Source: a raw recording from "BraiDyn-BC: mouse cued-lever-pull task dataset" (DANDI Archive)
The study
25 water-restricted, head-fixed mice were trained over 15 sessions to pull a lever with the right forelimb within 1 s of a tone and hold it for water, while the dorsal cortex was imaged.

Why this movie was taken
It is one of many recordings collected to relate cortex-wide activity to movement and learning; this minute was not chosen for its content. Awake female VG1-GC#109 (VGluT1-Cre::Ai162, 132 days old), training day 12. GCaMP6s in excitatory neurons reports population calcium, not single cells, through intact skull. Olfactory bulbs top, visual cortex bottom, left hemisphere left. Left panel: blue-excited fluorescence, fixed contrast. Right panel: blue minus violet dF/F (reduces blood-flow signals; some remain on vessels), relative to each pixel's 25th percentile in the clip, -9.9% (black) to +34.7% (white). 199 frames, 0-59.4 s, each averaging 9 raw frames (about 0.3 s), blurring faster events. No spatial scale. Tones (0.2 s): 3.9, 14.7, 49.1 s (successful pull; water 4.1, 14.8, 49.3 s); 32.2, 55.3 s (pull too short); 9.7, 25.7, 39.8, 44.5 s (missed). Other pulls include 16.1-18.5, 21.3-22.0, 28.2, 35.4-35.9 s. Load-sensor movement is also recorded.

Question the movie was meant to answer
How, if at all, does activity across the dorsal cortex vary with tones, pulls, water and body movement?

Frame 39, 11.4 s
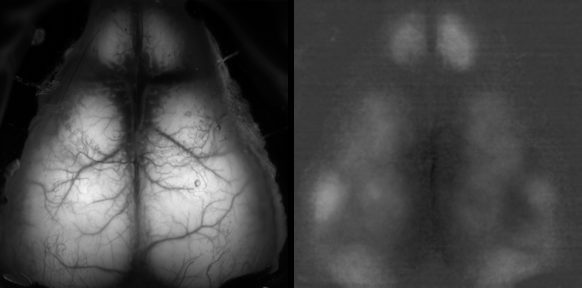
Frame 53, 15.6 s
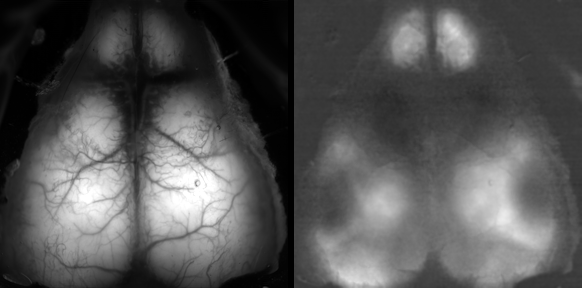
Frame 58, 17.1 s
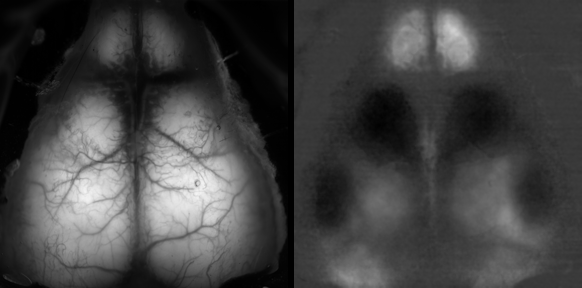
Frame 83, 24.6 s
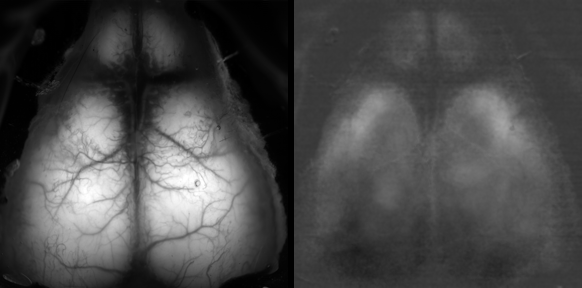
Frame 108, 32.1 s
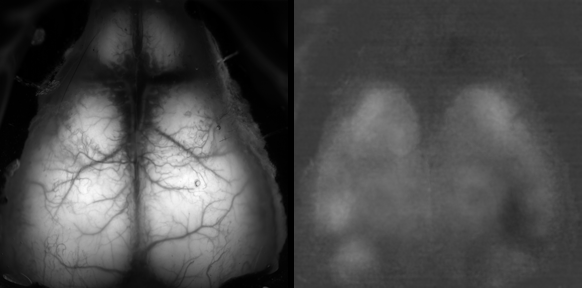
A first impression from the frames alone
Three of four missed tones met a broadly active cortical sheet; most tones that led to a pull did not. Frames: activity is high across both hemispheres around the missed tones at 9.7 s (seen at 9.9 s), 39.8 s (39.6 s) and 44.5 s (44.1 s, already dimming by the notes at 44.7 s). The sheet is weaker or patchier around tones that led to a pull: 3.9, 32.2 (seen at 32.1 s), 49.1 (49.2 s) and 55.3 s. Exceptions: the missed tone at 25.7 s met an anterolateral pattern with a dark rear, and activity was broad at 14.1 s before a success. Established: ongoing cortical state can alter sensory detection and action. Inference: a shared high-calcium state may mark inattention or an internally engaged cortex that does not turn the cue into a pull. Nine tones are far too few to decide, and frames that include the tone cannot count as pre-cue state.

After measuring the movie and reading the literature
Bright cortex at, not shown before, missed tones
In one minute of film, three of four tones that a mouse missed fell in moments when its whole cortex was bright, but only one of the four met a clearly bright cortex beforehand, and the pattern reversed in another session of the same mouse.

The mouse hears a tone and either pulls a lever or misses. The first reader saw a bright, broad cortex at three of four misses and suspected a state in which the cue is not turned into action. The tests that would decide this (30 Hz strictly pre-tone windows over whole sessions, with pupil and whisking) cannot be run on these files.

Only 1 of 4 misses, at 44.5 s, clearly met an already high sheet. In the two complete frames before the tone, four misses and five pulled tones overlap (AUC .55, p=.75; spread AUC .50). With nine tones only a large difference, about 4.3% dF/F, could have been detected, so a modest effect is not excluded.

What is seen is in the frames that contain the tone: 3 of 4 misses are brighter than all five pulled tones (AUC .95, p=.04). Uncorrected blue fluorescence agrees, so violet subtraction did not create it; motion and clipping did not either. Averaging matters more: each frame blends 0.3 s before and after tone onset, so it cannot show the state the tone met. The result is fragile. Over 14 tests family-wise p is .135 or .04 depending on the statistic; a timing shift of 0.10-0.15 s later weakens it to .056 while moving the preceding frame towards the claim (AUC .80, p=.10). Percentile scaling is fixed per pixel within the clip and does not favour any outcome.

None of two testable movies repeats it. The same mouse on day 4 reverses (p=.036, only two pulls); another mouse leans the same way without significance (AUC .81, p=.27). Pooled over 12 misses and 15 pulls from two mice, differences are -0.27 SD before and +0.06 SD at the tone (p=.42, .88). Sheet-wide brightening is common without tones: 21 episodes in a minute of rest. Two of five self-initiated pulls followed a broad sheet, so breadth does not prevent pulling. My inference is coincidence with ordinary fluctuations; cause is untested, and phantom tones match the effect in only 4-5% of shifts.

A rough phase analysis separated outcomes in two of four tone-frame tests but in no pre-tone test, and its mode fit was poor.

The passages of the source paper I read make no such comparison. Jacobs et al. already link global prestimulus state to misses (PMC7758730); Shimaoka et al. found no effect of ongoing bilateral activity on choice (PMC6510533); a preprint abstract links cue-time phase to lever pulling (PMC13738511). Nothing new is left in the level claim.

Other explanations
Probabilities are exclusive and sum to 100% with the best explanation.
(1) Cue-evoked, orienting or pull-related signal inside the tone frame, 15%. For: strongest at offset 0; pulls start 0-0.1 s after tones, so outcome and signal overlap. Against: day 4 is the reverse, pulled tones brighter.
(2) A real pre-tone level or spread effect on missing, 12%. For: Jacobs et al. saw slightly lower baseline fluorescence before choices; the preceding-frame AUC rises to .80 (p=.10) under a later timing assumption; the sample can only reject large effects. Against: pre-tone AUC .50-.65 at nominal timing, pooled -0.27, reversed in day 4.
(3) Phase or rapid onset of a spreading wave, 5%. For: posterior/medial activity then fills the sheet by the tone frame at 9.7 and 39.8 s, and one frame earlier at 44.5 s; tone-frame phase gave p=.032 here (rest-derived mode) and p=.036 in day 4 (mode from this clip). Against: the other two tone-frame tests gave .10 and .14, all pre-tone phases p=.19-.53, mode fit poor (R2 .03-.10), sessions not registered.
(4) Optical, motion, clipping or blood-flow artefact, 3%; residual blood signal cannot be separated without the violet channel.

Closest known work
Nearest: PMC7758730 (opened; Jacobs et al. 2020). Same: mouse widefield calcium, global state before a cue, response versus no response; higher 3-6 Hz power before misses and slightly lower mean baseline fluorescence before choices. Differs: large samples, wheel task, a band that 0.3 s frames cannot measure. Nothing is left as new in the level/engagement idea; this clip adds only an unreplicated coincidence.
PMC6510533 (opened; Shimaoka et al. 2019): bilateral ongoing activity had no effect on choosing the correct side or no-go in a visual task.
PMC13738511 / PMC13746218 (opened, only abstract available): in mouse cortex-wide calcium imaging, phase of a resting rotational mode when a randomly timed cue arrives predicts whether the lever is pulled. Differs: phase, not level; the abstract does not name its data.
PMC9671502 (not opened, search summary only): cortex-wide activity before self-initiated lever pulls.

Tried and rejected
Pre-tone windows of 1, 2 and 3 frames; mean and spread; seven offsets; label permutation, circular shift and phantom tones; timing shifts of +/-0.15 s; uncorrected blue panel; anterior/middle/posterior traces; rotational phase (poor fit); load (no correlation here, rho -.002, or at rest .03; .72 and .54 in two task clips); self-initiated pulls; motion, clipping and off-brain checks. No pre-tone window separated outcomes at p<.05. Apart from the 14-test family-wise check, p values are uncorrected.

